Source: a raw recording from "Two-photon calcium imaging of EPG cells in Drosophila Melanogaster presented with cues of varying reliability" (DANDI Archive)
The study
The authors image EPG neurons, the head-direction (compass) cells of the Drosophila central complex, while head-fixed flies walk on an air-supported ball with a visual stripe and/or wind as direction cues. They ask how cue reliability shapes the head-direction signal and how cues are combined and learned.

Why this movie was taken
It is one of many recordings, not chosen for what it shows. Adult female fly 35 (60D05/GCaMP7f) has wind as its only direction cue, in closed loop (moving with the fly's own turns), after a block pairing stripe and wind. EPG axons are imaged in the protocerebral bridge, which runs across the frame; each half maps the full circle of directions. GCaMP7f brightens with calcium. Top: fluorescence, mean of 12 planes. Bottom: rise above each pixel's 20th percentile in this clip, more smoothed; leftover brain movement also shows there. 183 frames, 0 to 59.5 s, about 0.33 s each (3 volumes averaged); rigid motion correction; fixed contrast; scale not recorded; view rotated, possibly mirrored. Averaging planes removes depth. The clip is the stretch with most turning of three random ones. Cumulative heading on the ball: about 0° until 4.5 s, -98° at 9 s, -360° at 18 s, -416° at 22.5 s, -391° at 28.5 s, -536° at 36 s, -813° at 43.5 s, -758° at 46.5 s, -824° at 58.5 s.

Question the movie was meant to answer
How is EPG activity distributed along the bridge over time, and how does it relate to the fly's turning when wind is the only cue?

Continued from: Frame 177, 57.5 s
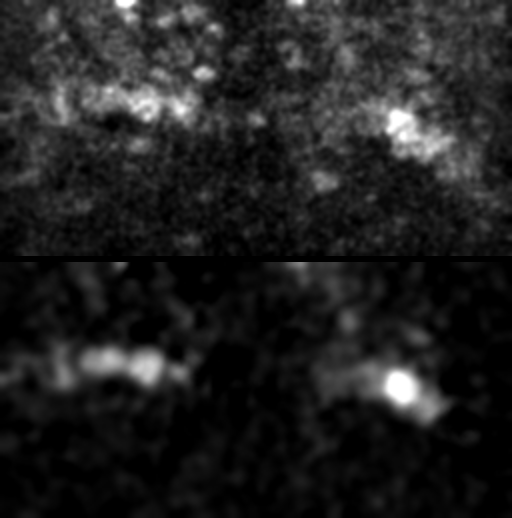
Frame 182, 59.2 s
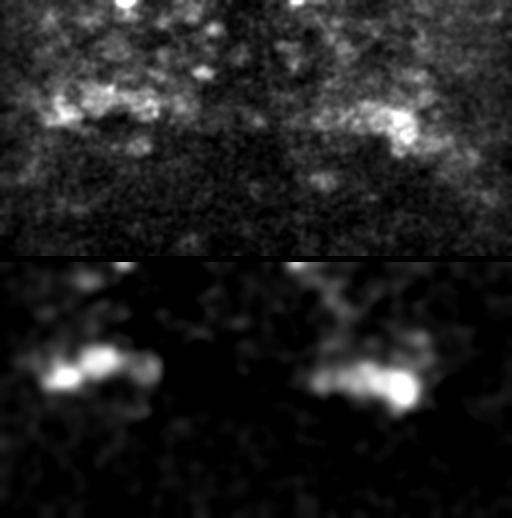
The compass gives up its forward step and rotates backward by about one glomerulus as drive rises. The EPG copies hold the forward position until 57.9 s. By 58.2 s the outermost active glomerulus beside the cell bodies brightens while its neighbour toward the midline is still strong, and that neighbour then fades gradually to 59.2 s. In the other half the same glomerulus stays dominant, but its outer shoulder is largely gone by 58.5 s as calcium spreads toward the midline.

The opposite-side PEN population probably recruits the new EPGs first, and the inhibition recruited by a stronger bump then trims the old side.

Both copies end close to the heading held from 52.6 to 56.9 s, so the step I described at 57.5 s was a brief excursion. The ball turns back only 6° between 57 and 58.5 s, much less than the bump's 30° or so, and it is still about 55° forward of where it was when this heading was first taken up. A turn alone therefore explains little of the return, unless it was brief and fell between the listed headings; wind anchoring or a slip is likelier. The two halves still move as one heading signal.

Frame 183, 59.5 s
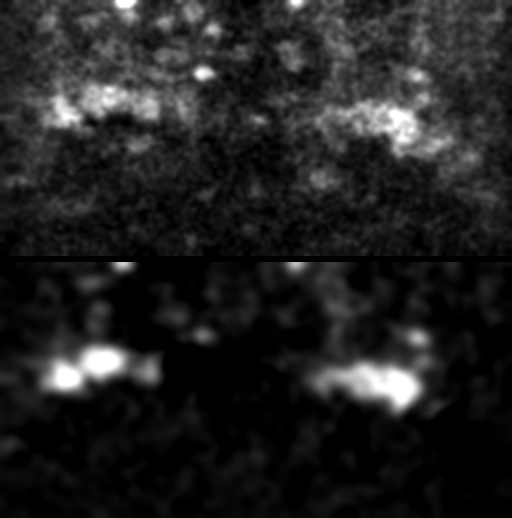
The compass holds its heading while its drive rises slightly. In the half beside the cell bodies, EPG calcium strengthens in the same two outer glomeruli. In the other half the same glomerulus still dominates, with its neighbour toward the midline a little brighter. Because both copies gain without moving, a shared increase in excitation is likelier than a one-sided PEN push, though a single 0.33 s step is close to frame-to-frame flicker. The backward rotation seen to 59.2 s has therefore stopped, at least briefly, near the heading held from 52.6 to 56.9 s.

Across the clip the two bridge halves moved together, as expected of one heading signal. From moment to moment that signal tended to move with the fly's turns, and every clear counter-turn carried it backward. Long forward turns did not add up: the ball turned more than two full circles, but the bump was never seen to travel once round the bridge. With wind alone the compass was probably updated by turns yet slipped repeatedly; wind and self-motion cannot be separated here.

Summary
EPG neurons hold heading as one bump of activity on a ring, copied into each half of the bridge. From other work, recurrent excitation and inhibition maintain the bump, PEN input rotates it and ring neurons carry wind.

At 0 s, GCaMP7f calcium was raised in inner glomeruli of the half beside the cell bodies and outer glomeruli of the other. The copies faded in place, slipped backward by 4.6 s before any turn, and lay farther back at 10.5 s although the ball had turned 124° forward. They moved forward by 16 s. Between 23.5 and 28 s they followed a counter-turn, a 100° forward swing and a 96° return. They jumped backward at 32.0 s without a matching turn and slipped back again to 36.0 s. A large forward step (36.3–37.3 s) was followed by wavering and backward movement during another 125° of forward turning. From 43.8 s the bump followed two counter-turns (43.5–45 and 51–52.5 s), with a second heading at 48.1 s between them. It ended strong, about two to three glomeruli behind its start.

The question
EPG activity formed one patch in each half, usually one to four glomeruli wide, and the patches moved together (correlation of their centres 0.98), consistent with one heading signal. Turning moved this signal but did not fix its position. Over 1.5 s steps, bump movement correlated with turning (magnitude 0.6, strongest with a delay of 0.3–0.6 s), and all four counter-turns of 28° or more carried it backward. In the same fly before pairing, turns moved the bump the same way. Long forward turns did not accumulate: the ball turned 824°, but the bump stayed within about four glomeruli, apart from brief signs of wrapping. At 23.5 and 46.1 s the ball headings are equal, modulo 360°, yet the bump lies about three glomeruli apart; 36.0 and 46.1 s look similar although headings differ by roughly 140°. The offset changed several times, most clearly near 10, 32, 33–36 and 40–43 s. Wind and self-motion stay inseparable, and turns shorter than 1.5 s could be missed.

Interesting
1. Some relocations without a matching turn followed weak activity (4.6, 10.5 and 32.0 s). Weak drive may recruit too little inhibition, letting rivals win. Low to moderate confidence: the slips at 33–36 and 40–43 s did not need a collapse, and shifts after other drops (48.1, 52.0 s) fit turns. Test: align bump amplitude and offset with full-rate heading and walking speed, then silence the Δ7 or ring neurons in separate experiments.

2. Calcium in the putative somata does not follow heading alone. One beside the bridge brightened at 46.1 s but not clearly at 36.0 or 59.5 s, despite similar bumps. This weakens my tuning claim; somatic calcium may depend on firing history, or the spot may not be an EPG soma. Low confidence. Test: sparse labelling with soma and axon imaged together.

3. Counter-turns were followed better than forward turns. Four counter-turns totalling 234° moved the bump about 200°, whereas forward turns were largely cancelled by backward slips. In the same fly before pairing, the offset from the ball was far steadier. Pairing may have left a wind association that pulls the bump back, or turn inputs from the two sides may be unequal. Low confidence: one clip each, and this one has much more turning. Test: rotate wind in open loop in both directions, before and after pairing.

